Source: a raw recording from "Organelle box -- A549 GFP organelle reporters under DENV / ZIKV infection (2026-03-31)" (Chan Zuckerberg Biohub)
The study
Live A549 human lung adenocarcinoma cells, each well carrying one GFP-tagged organelle marker (SEC61B, TOMM20, EEA1, PEX3, CLTA or RAB11A), were imaged in 3D every 6 h on a spinning-disk confocal, in two uninfected replicate wells, a dengue-infected well and a Zika-infected well.

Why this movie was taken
It is one of nine fields from well C5 (dengue virus), collected to compare organelles across conditions; it was not chosen for what it shows. Left: GFP-CLTA, a marker for clathrin-coated vesicles, as a maximum projection that may not span the full cell depth (gamma 0.7; brightest parts can saturate). Right: label-free phase, one plane, of the same field. Scale 0.352 µm per pixel. Only four frames, at 0, 6, 12 and 18 h after the first; filming began a few hours after virus was added, dose not given. No channel reports which cells are infected. Cells can move, divide or detach unseen between frames. Bleaching, drift and focus are uncorrected. Fields of one well may overlap and are not independent replicates.

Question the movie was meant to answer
Do the GFP-CLTA distribution and brightness, or the shape and number of cells, change over 18 h in a dengue-exposed well, and does any change differ from uninfected or Zika wells?

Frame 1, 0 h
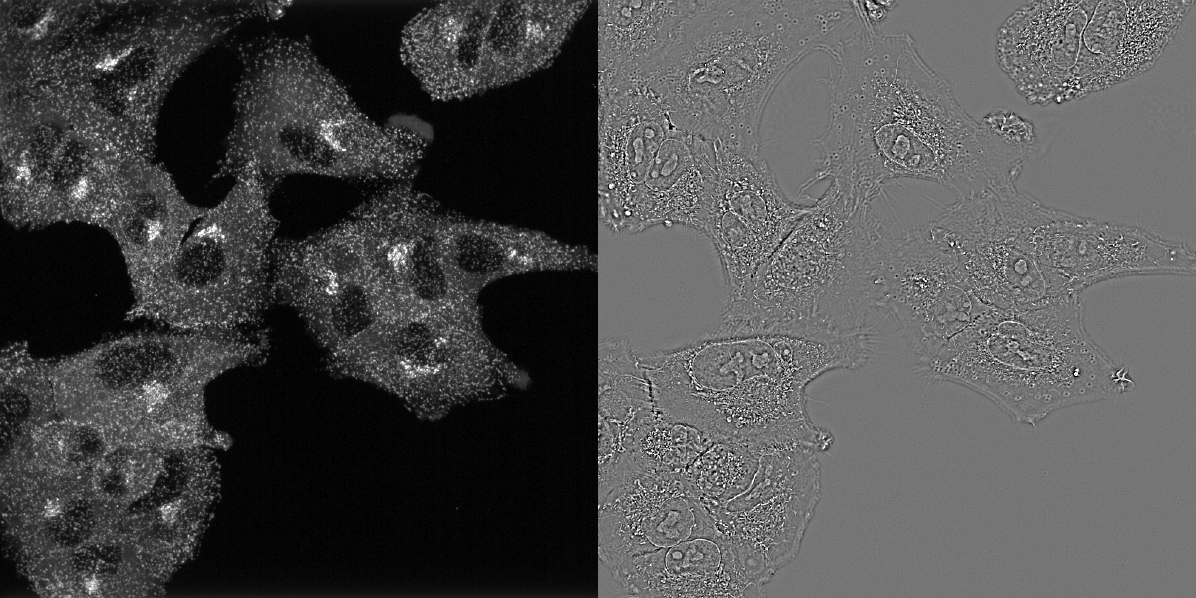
These A549 cells are running clathrin traffic at what looks like a normal steady state. Clathrin light chain A helps build the triskelion coats that bend membrane into vesicles, and GFP-CLTA labels two main sites here. Small puncta are scattered across every cell and out to its margins, as expected for coated pits and vesicles at the plasma membrane plus some on endosomes; the projection cannot separate these. A dense cluster beside most nuclei is probably clathrin on the trans-Golgi network and nearby endosomes, where cargo is sorted toward lysosomes. The haze between puncta is probably unassembled cytosolic clathrin, and the nuclei largely exclude it.

In other work, dengue virus commonly enters by clathrin-mediated endocytosis (PMC2592694), fuses from acidified endosomes, replicates on ER membranes and matures through the Golgi. Filming began hours after virus was added, so much of the first entry has probably passed; the experiment now asks whether infection later alters clathrin or the cells.

The cells are well spread, joined in islands with open substrate between them, and have intact nuclei with prominent nucleoli. Three cells carry a small protrusion at a free edge, the largest about 16 µm across. These hold diffuse GFP-CLTA and few or no puncta and look folded or granular in phase, so they are probably membrane ruffles or blebs, though attached cell remnants would look similar. No widespread rounding is evident, but infection status is unknown.

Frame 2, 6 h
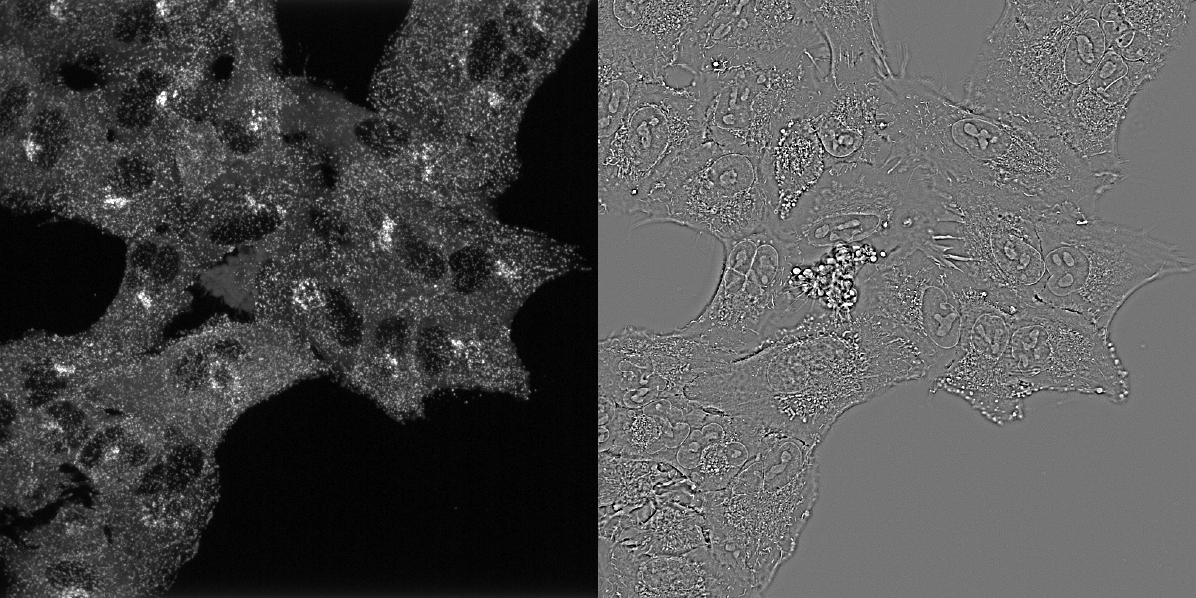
The A549 cells have spread and moved together over these 6 h, turning loosely linked islands into a nearly continuous sheet, and cell cover in the field has risen from about 56% to 67%. The gaps between the upper and central cells have mostly closed, and the isolated group at the upper edge now meets its neighbours. The reverse has happened inside the lower-left group, where cells have pulled apart along narrow clefts. More nuclei lie in view, through division, immigration or both; six-hour sampling cannot tell which.

Clathrin traffic continues: GFP-CLTA puncta still cover the cells, and most keep a juxtanuclear cluster. Some clusters look looser, one almost ring-like, perhaps from a rearranged trans-Golgi or a flatter cell.

One cell has probably died. A refractile, blebbed mass at the sheet's centre carries diffuse GFP-CLTA with almost no puncta, as if coat assembly has stopped. A compact granular cell bordered by small blebs has also appeared at upper left, but it still carries puncta, so it may be stressed or just thick. The edge protrusions seen at 0 h are no longer recognisable. Blebbed, puncta-poor remains also occur in an uninfected field of this experiment, so one death is not evidence of dengue injury.

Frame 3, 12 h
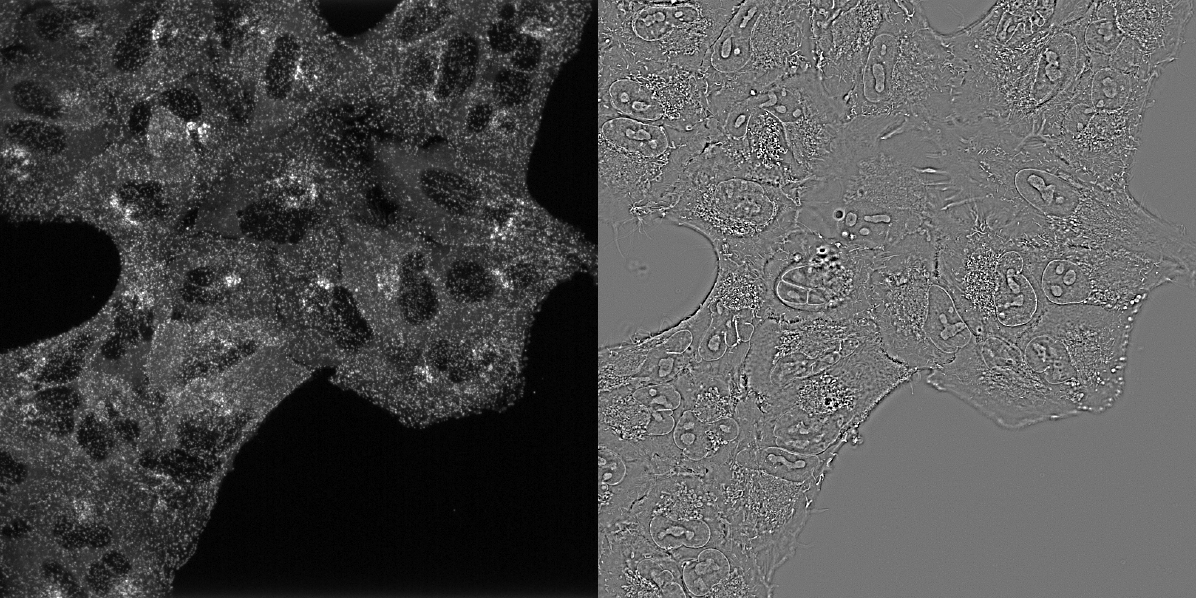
The A549 cells are still closing ranks: the cleft in the lower-left group has filled, the bay above the central cells has shrunk to a small notch, and the upper-right group has advanced over bare substrate. Spreading and migration probably drive this, with division possibly adding cells, since more nuclei are now crowded into view.

The dead cell's blebbed mass has mostly gone, leaving a few refractile bodies, and puncta-bearing cells occupy its site. It may have detached, broken up or been partly engulfed by neighbours; the interval hides which.

Clathrin coats still form throughout the sheet. Several juxtanuclear clusters look dimmer and more open, notably in the central cells, though compact ones persist. Trans-Golgi and endosomal membranes may be spreading as cells flatten or polarize; dengue remodelling is possible, but bleaching or focus could contribute. A hazy, puncta-poor area beside one intact nucleus probably reflects cell thickness or overlap, so it is not by itself evidence of death.

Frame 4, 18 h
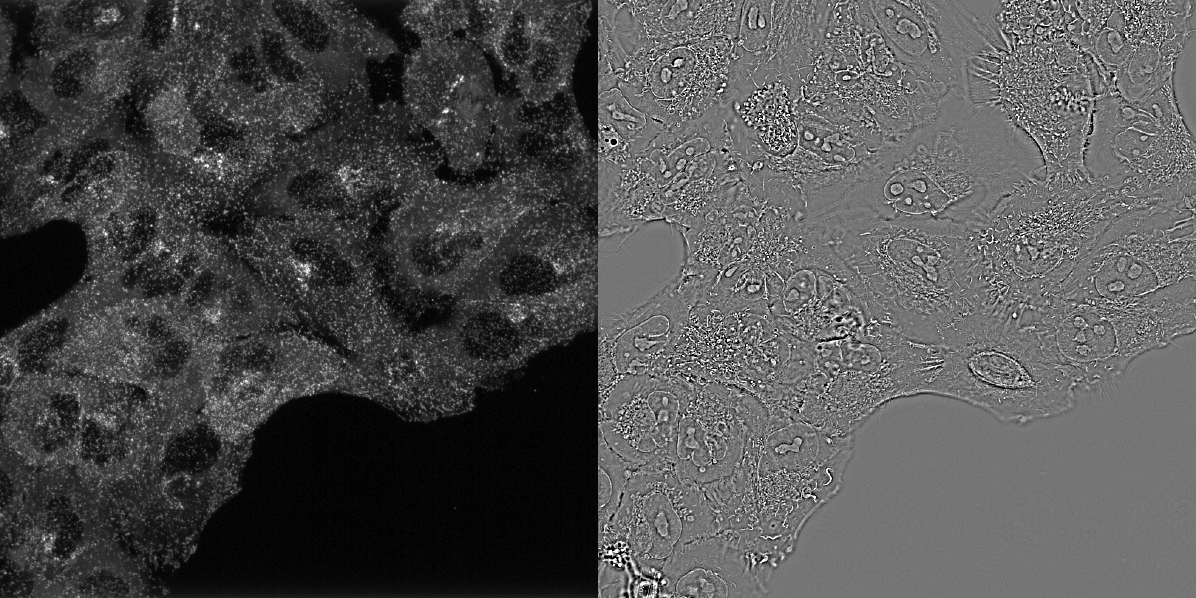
One A549 cell near the upper right is very probably in metaphase. Phase shows no nuclear outline or nucleoli there, but a bar of dense bodies about 12 µm long, as expected for condensed chromosomes aligned on a plate. GFP-CLTA forms two fibrous hazes, one on each side of that bar, with a darker band between them where the plate lies. In other work, GFP-tagged CLTA in mitotic cells lies on the spindle as well as in coated pits, in a complex that crosslinks and stabilises kinetochore fibres (PMC7875487), so these hazes are probably the two half-spindles. The few bright aggregates beside them may be leftover Golgi or endosomal clathrin. The cell has pulled back from its neighbours, leaving dark gaps and spiky retraction fibres along its side. Division is therefore probably one source of the crowding, though chromosomes are not labelled.

Elsewhere the sheet keeps remodelling: the right-hand groups have merged across the bare bay, and the left-hand gap has roughly halved. Puncta still fill the cells, so clathrin coats persist. Juxtanuclear clusters are generally fewer or dimmer: the brightest patches have lost about a third of their 0 h signal, against about 17% for the typical signal across the cells. Bleaching may explain part of this and dispersal or flattening the rest; fine detail is as sharp as before, so focus is a weak explanation. Clusters dim in the uninfected wells too, so this is not dengue-specific. A granular cell at upper left looks much as one did at 6 and 12 h, and a refractile mass at the lower-left edge may be dying, but there is no widespread cell loss.

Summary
Clathrin coats in these A549 cells bud cargo vesicles from the plasma membrane, trans-Golgi network and endosomes. At 0 h, GFP-CLTA puncta covered every cell, and most cells had a dense juxtanuclear cluster, probably trans-Golgi and nearby endosomal clathrin. The cells formed loosely linked islands covering about 56% of the field.

By 6 h they had spread or migrated into a nearly continuous sheet, around one blebbed, probably dead cell whose GFP-CLTA was diffuse, while narrow clefts opened inside the lower-left group. By 12 h the clefts had closed, most of the dead mass had gone and puncta-bearing cells occupied its site. More nuclei were in view, and several juxtanuclear clusters looked dimmer and more open.

At 18 h cover had reached about 76%, and one upper-right cell, very probably in metaphase, had pulled back from its neighbours. Division therefore probably contributes to the crowding, alongside immigration. Puncta persisted throughout, so coats were still present at every time point; four snapshots cannot show how fast they turned over.

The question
The movie answers the first part. Cell cover rose at every step (56, 67, 72 and 76%), fastest in the first 6 h, and cells changed from islands to a crowded sheet without widespread rounding or loss. GFP-CLTA puncta stayed widespread. The typical signal across the cells fell about 17% over 18 h and the brightest, mostly juxtanuclear patches fell about 32%, mainly after 6 h. Bleaching can explain part of this; flattening, crowding or Golgi dispersal could explain the rest. Fine detail stayed equally sharp, so focus is a weak explanation.

The second part has only a tentative answer, from other fields of the experiment. Cover rose in three uninfected fields (60 to 79%, 65 to 91%, 58 to 77%), a Zika field (65 to 88%) and a second dengue field (51 to 76%), so growth and spreading show no dengue effect here. Bright patches dimmed everywhere: by 32 and 39% in the two dengue fields, 33% in the Zika field and 19 to 25% in the uninfected ones. Scaled to each field's overall signal, this field lost 18%, the second dengue field 26%, the Zika field 22% and the uninfected fields 13 to 17%. Stronger loss in virus wells is a hint, not a result: there is one well per virus and few fields, infected cells are unmarked, and 0 h is not a pre-infection baseline. Several wells per condition would be needed. In other cell types, dengue and Zika infection expanded or dispersed the Golgi by 48 h (PMC8648732), so later times would be informative.

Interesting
First, a compact, granular cell in the upper left, with raised GFP-CLTA haze, appears at 6, 12 and 18 h. If it is one cell, it survives about 12 h without fragmenting, which weakens the idea that it is dying; it may be stressed or simply thick. Confidence is low to moderate. Faster 3D imaging with a viability dye and dengue antigen staining would test this.

Second, neighbours may engulf the dead cell. At 12 h a cell with a creased or lobed nucleus sits on its site with refractile bodies against that nucleus, and similar bodies lie against lobed nuclei there at 18 h, but they could sit above the cells. Confidence is low. Lobed nuclei also occur in uninfected fields, so they are not a sign of dengue. A labelled-corpse assay with a pH-sensitive dye and a membrane marker would test engulfment.

Third, the 18 h mitotic cell has a GFP-CLTA haze on each side of a bar of probable chromosomes, as expected for spindle clathrin. A mitotic cell in an uninfected field at 18 h also pairs chromosome-like bars with a GFP-CLTA haze, so this is probably ordinary mitosis. Confidence is high for mitosis, moderate for spindle binding and low for the idea that the bright aggregates beside it are dispersing Golgi. DNA, tubulin and trans-Golgi labels imaged every few minutes would test these.

